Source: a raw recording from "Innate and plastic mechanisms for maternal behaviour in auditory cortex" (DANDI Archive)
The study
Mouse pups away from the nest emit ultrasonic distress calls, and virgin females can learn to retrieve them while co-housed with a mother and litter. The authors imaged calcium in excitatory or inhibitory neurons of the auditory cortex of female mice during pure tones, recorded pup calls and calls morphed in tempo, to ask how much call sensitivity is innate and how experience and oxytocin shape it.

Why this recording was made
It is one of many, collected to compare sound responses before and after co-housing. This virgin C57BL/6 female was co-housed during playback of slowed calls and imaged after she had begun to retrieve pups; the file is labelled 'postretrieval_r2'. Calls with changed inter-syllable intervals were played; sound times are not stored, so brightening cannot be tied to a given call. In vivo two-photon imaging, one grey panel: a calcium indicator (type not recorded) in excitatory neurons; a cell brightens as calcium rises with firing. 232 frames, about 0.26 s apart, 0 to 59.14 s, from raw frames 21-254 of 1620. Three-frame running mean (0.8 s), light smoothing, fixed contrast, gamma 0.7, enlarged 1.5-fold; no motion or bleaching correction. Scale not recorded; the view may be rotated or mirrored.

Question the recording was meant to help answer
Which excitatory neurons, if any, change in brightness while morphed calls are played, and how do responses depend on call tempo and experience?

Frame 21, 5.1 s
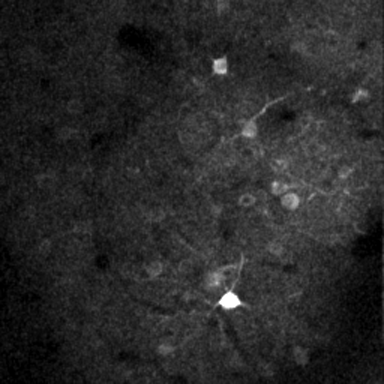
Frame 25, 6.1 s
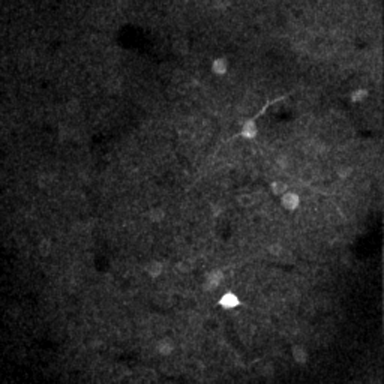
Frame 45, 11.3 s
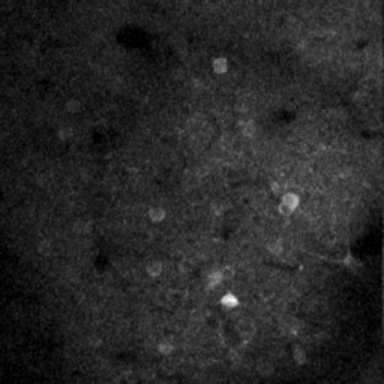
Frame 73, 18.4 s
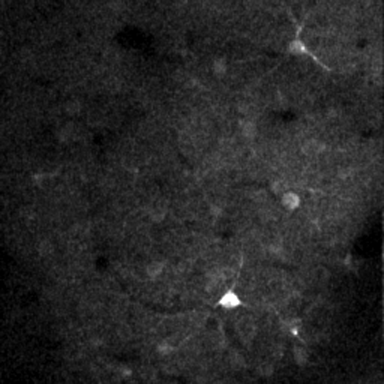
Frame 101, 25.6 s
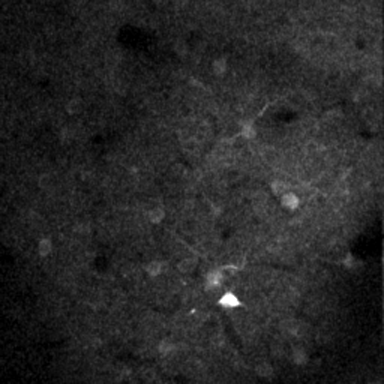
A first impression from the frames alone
One modest neuron and the neuropil return together about every 10 s. Seen: the soma and dendrite rise near 5, 15, 25.5, 35.7, 45.7 and 56 s, with most rises accompanied by a small neuropil increase, while brighter neurons fire irregularly. From the earlier summary, two other recordings of this field keep the same 40-frame schedule. Inference: this cell probably follows something delivered on each trial, most simply playback, so the most dramatic cell is not the best sound-response candidate. A slow internal rhythm or a non-auditory trial cue is less likely but not excluded by this movie.

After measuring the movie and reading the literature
One auditory neuron answers every ten-second trial
In one mouse, a single neuron in the hearing part of the brain brightened near all 18 points of a hidden 10.24-second schedule in three one-minute clips (promptly in 12, with a variable delay in the 6 of one clip), which is probably pup-call playback, although no sound log or silent recording was available to prove it.

Three needed tests could not be run: alignment to the playback log, silent trials, and complete raw traces. That the event is a pup call is therefore inferred. What can be tested is whether the neuron follows a trial schedule.

It does. In the main clip the soma beside the small vessel brightens six times, 40 frames (10.24 s) apart, by 48-126% over baseline, with its dendrite. No other period between 25 and 65 frames fits as well, and 6 of 6 scheduled rises exceed any other rise. The far brighter neuron below rises at the schedule point in 1 of 6 trials. The surrounding tissue brightens in 5 of 6, mainly on the right, and often off schedule, so 'field-wide every 10 s' is too strong.

The useful test came from arithmetic. All six files hold 20 frames plus a multiple of 40, and the main rises fall at raw multiples of 40. That predicts the timing elsewhere. Tissue locking is at or near its maximum there in 3 of 5 other movies, weak in one and absent in rec_15981127 (rank-sum p = 5e-4, or 0.04 from the mean neuropil step).

The same neuron was found in both other clips of this mouse. In the naive clip 6 of 6 rises are prompt. In rec_15981127 6 of 6 fall in a window reaching 8 frames after the point, but that window was chosen after seeing the traces, and a tight one gives 0 of 6. The fair count is 12 of 12 prompt responses in two clips, plus six variably delayed ones. Among 729 positions tested per clip, only those on this cell pass in all three.

Artefacts are unlikely. A stable bright cell and a vessel show no matching step; dark pixels change by 2.0% or less in all movies; large displacement affects one main trial. Frame averaging can blur an onset by about one frame but cannot create the rhythm. Small movement at trial start is not excluded: motion speed ranks 6 and 3 of 40 in the post-retrieval clips. A click or arousal cue would also fit.

The clips show about 18 of some 120 trials, so whole-session reliability is unknown. Reliable sparse responders are already known, and so is study of day-to-day stability; the source paper could not be opened. This is one probable sound-responsive neuron in one mouse. Its main use is to recover the missing schedule; longer responses after co-housing could be checked against the playback log.

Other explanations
Non-auditory trial cue (speaker click, shutter, light, startle or arousal; about 0.1): not excluded. Light leak disfavoured: dark pixels step +1.7, +0.6, +0.6% in the three NV57 clips (2.0% at most in any of the six movies; ranks 3-18 of 40), vessel shows no matched rhythm, and the bright neuron does not follow. Startle: x-steps are tiny in five of six main trials, but motion speed ranks 6 and 3 of 40 in the two post-retrieval clips (11 in the naive one), so a small movement is possible.

Slow internal rhythm (about 0.05): it would have to keep phase with raw frame number in separate files and animals, and does not explain the predicted-phase results. Disfavoured; no silent recording to exclude it.

Motion or focus artefact (about 0.03): affects main trial 4; the dendrite, the five other trials and the naive clip stand.

Neuropil bleed (about 0.01): ring-subtracted steps are large, and in rec_15981127 the cell rises without a neuropil step.

Chance (about 0.01): the only grid discs passing in all three clips are on this cell.

Processing and excerpting: the 3-frame running mean smears onsets by about one frame and can put a rise before its true start; it cannot make a 40-frame rhythm, nor can smoothing, gamma or fixed contrast. Single-plane imaging, no projection. Excerpting matters more: the clips show about 6 of about 40, 30 and 50 possible trials (18 of about 120, inferred from frame counts), so reliability over whole sessions is unknown, and how the excerpts were chosen is not stated.

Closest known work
Nearest opened: PMC7459331 (passages): about 5% of layer 2/3 auditory neurons reliably answer a trained sound. Same: sparse, reliable single-cell responders. Different: reward training produced them, whereas this cell already answered 6 of 6 points in the naive clip. Left as new: only one cell followed through pup co-housing in one mouse, and the recovery of the missing 40-frame schedule.

PMC9347310 (opened, passages): identified auditory excitatory neurons followed over days, complex sounds more stably represented than tones. Same: one cell tracked across sessions. Different: no pup calls or maternal experience.

PMC11538960 (opened, passages): two-photon responses of layer 2/3 neurons to ultrasonic syllables in developing mice; different age and calls.

PMC13321355 (opened, passages): pup-call responses by brain-wide activity mapping; no two-photon passage found.

PMC8387235 (opened, no two-photon match).

PMC7677212 (source, not openable): same animals and question; cannot tell if this cell is shown.

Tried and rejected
Population-vector similarity to recover the order of call types: in main, trials 1 and 6 match best (r 0.44), but this falls to 0.11 without tissue near this cell and the bright neuron; not claimed. In rec_15981127 the population shows little third-trial repeat (0.14 at lag 3, 0.17 at lag 4), against the cell-level hint. Neuropil alone as trial marker: rejected, irregular, and rank 38 of 40 in rec_15981127. Other cells: none of seven tested holds the schedule in all three NV57 clips, and of 729 grid discs only those on this cell do. Tight-window locking in rec_15981127: rejected, 0 of 6 at -2 to +2 frames. A first registration script failed on a library argument and was rerun.

